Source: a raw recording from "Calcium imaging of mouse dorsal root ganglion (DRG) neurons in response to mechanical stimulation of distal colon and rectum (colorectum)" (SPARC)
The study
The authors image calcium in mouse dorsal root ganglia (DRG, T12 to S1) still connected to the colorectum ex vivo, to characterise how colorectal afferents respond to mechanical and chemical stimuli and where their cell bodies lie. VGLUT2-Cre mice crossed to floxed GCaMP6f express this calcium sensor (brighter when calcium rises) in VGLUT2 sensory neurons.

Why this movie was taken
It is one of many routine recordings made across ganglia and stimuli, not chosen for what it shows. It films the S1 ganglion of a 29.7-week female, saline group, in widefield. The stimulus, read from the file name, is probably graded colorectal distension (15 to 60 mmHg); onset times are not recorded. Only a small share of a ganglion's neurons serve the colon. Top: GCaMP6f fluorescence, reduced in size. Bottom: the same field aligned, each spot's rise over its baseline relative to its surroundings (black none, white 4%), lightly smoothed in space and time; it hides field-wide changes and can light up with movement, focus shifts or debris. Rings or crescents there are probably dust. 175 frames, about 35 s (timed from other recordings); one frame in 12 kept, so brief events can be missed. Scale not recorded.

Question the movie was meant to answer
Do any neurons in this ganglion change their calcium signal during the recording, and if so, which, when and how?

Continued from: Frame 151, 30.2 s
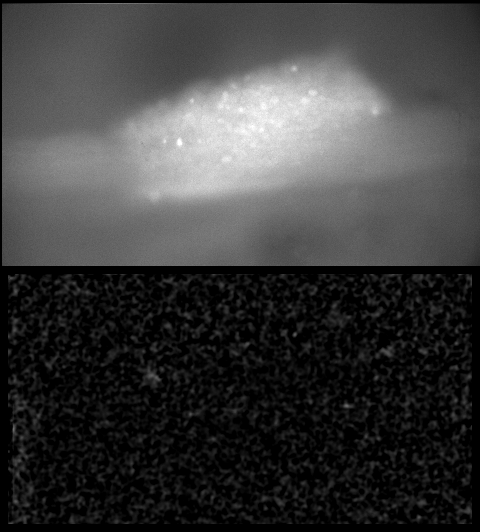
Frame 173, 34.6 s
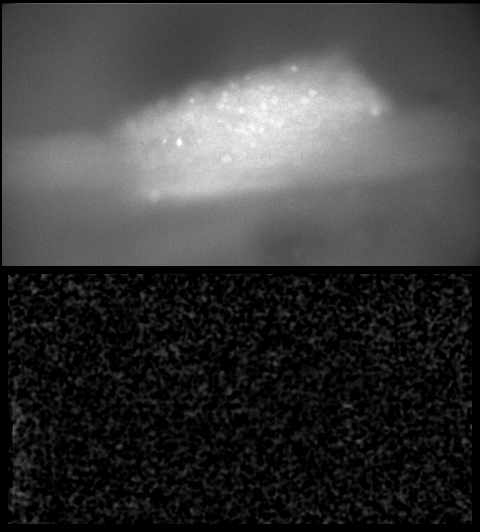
The neuron in the lower half of the ganglion, between its middle and the pointed end, gives its largest calcium transient, at the same place in the tissue as its activity at 23 and 25 s. Its compact, filled spot is faint at 30.8 to 31.0 s, climbs to a peak near 32.0 s, is weaker by 33.2 s, almost lost at 33.8 s and absent at 34.6 s. The raw fluorescence at the spot rises by about 5%, and the climb over about a second suggests several spikes adding calcium before pumps and buffers clear it. The ganglion holds still and the dust crescents stay absent, so displacement is excluded; no soma is distinct there at rest, so the cell is probably dim or deep.

This burst begins more than a second after the fourth displacement ended, with no further pull on the ganglion, so stretch is unlikely to drive it directly. Spontaneous firing or a late after-effect fits better.

A faint streak nearby, toward the pointed end, barely changes throughout, unlike a transient. A patch on the slanting edge appears only around 33.8 s, which suggests edge movement. The weak upper-margin candidate fades without returning.

By 34.6 s no soma stands out.

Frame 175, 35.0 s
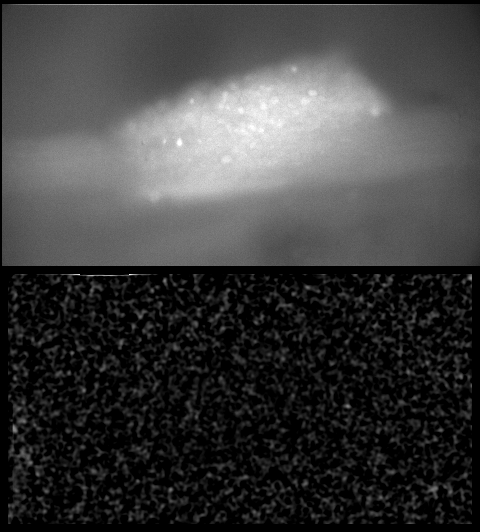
The ganglion's neurons end the recording at rest: no soma raises its calcium over these last 0.4 s. The lower-half neuron that fired at 31 to 33 s stays dark, so its calcium has returned to baseline without another burst. The faint streak toward the pointed end shrinks to a speck but stays put, unlike a transient that rises and clears. The flicker coarsens across the whole field at 35.0 s, inside and outside the ganglion alike, so it is noise rather than wider firing.

Over the whole movie, three neurons are well supported, each with repeated soma-sized transients of 2 to 5% in the raw fluorescence: one beside the brightest soma, one mid-ganglion and one in the lower half. The ganglion itself was displaced four times for about five seconds, each time further, which is what a series of rising pressure steps would do. Only the mid-ganglion neuron was confined mainly to the two largest displacements, so it is the best candidate for a distension-sensitive afferent. The others fired partly or wholly outside them and may be spontaneously active. Most somata showed no response, but spikes that do not invade the soma, or cells out of focus, would be missed.

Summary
The S1 ganglion holds the somata of sensory neurons whose axons link peripheral targets to the spinal cord. Spikes that invade a soma open voltage-gated calcium channels, GCaMP6f brightens, and pumps and buffers then clear the calcium. Most somata stayed at rest. A neuron above the brightest soma rose by 1.2 s and was gone by 5.2 s, and a mid-ganglion spot peaked at 3.8 s, both before the tissue moved. The whole ganglion was then displaced four times for about five seconds, each time further: 5.0 to 10.0, 11.5 to 16.4, 18.1 to 23.0 and 24.5 to 29.5 s. A neuron beside the brightest soma fired during the first (5.4 to 10.5 s), after the second (16.3 to 17.9 s) and during the third (19.3 to 22.3 s). A different mid-ganglion neuron fired only from 18.7 to 29.0 s. A neuron below the large, pale soma rose from about 17.3 to 21.3 s, and a lower-half neuron peaked at 23.3, 25.2 and 32.0 s. Points on upper-margin and pointed-end somata followed the displacement. The ganglion ended at rest.

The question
Yes: at least three neurons change their calcium repeatedly. They are the one beside the brightest soma, the mid-ganglion one (peaks at 19.7, 22.3, 24.9, 26.4 and 28.6 s) and the lower-half one. Each gives a filled, soma-sized rise of 2 to 5% in the raw fluorescence, falling in place over about one to two seconds while the tissue is still. Three further sites, each with a single rise of 3 to 4%, are probable: above the brightest soma (peak 2.0 s), mid-ganglion (3.8 s) and below the pale soma (20.5 s). A broad patch on the lower edge (0 to 1.4 s) and one near the upper margin (28.4 to 30.2 s) are weak. The brightest soma cannot be judged, because its centre is at the top of the recorded range.

No pressure was recorded, but the four displacements probably mark distension: this laboratory's published protocol uses four 5 s steps of 15, 30, 45 and 60 mmHg (PMC6513768), and a second recording of this ganglion moves at the same times, whereas a recording under mucosal shear shows no such series. On that reading the mid-ganglion neuron responds only around the two largest steps. No neuron follows all four.

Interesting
1. The mid-ganglion neuron may be a high-threshold muscular afferent, a class that made up 45.5% of colorectal afferents found in S1 (PMC6513768). It was silent through the first two displacements and fired in bursts in the third and fourth. Against this, one rise began about 0.4 s before the fourth. Confidence is moderate to low. Repeated sequences with logged pressure, steps in random order and the full frame rate would test it.

2. The neurons beside the brightest soma and in the lower half fire out of step with the displacements, so they may be spontaneously active or serve another target. In the second recording the same spot beside the brightest soma is active before any displacement, which supports a real neuron with spontaneous firing. A long recording without distension would test this; tetrodotoxin, with a blocker of resistant sodium channels, would show whether spikes cause the transients.

3. The ganglion's stepped displacement could serve as a built-in record of stimulus timing. Distension pulling on the attached nerve is likelier than muscle contraction, because the movements are square, timed and graded, and this group's published bath contains nifedipine, which relaxes gut muscle (PMC6513768). If it was present here, L-type channels in the somata would also be largely blocked, and other calcium channels would carry most of the signal. Filming the colon alongside the ganglion with pressure logged would test this.

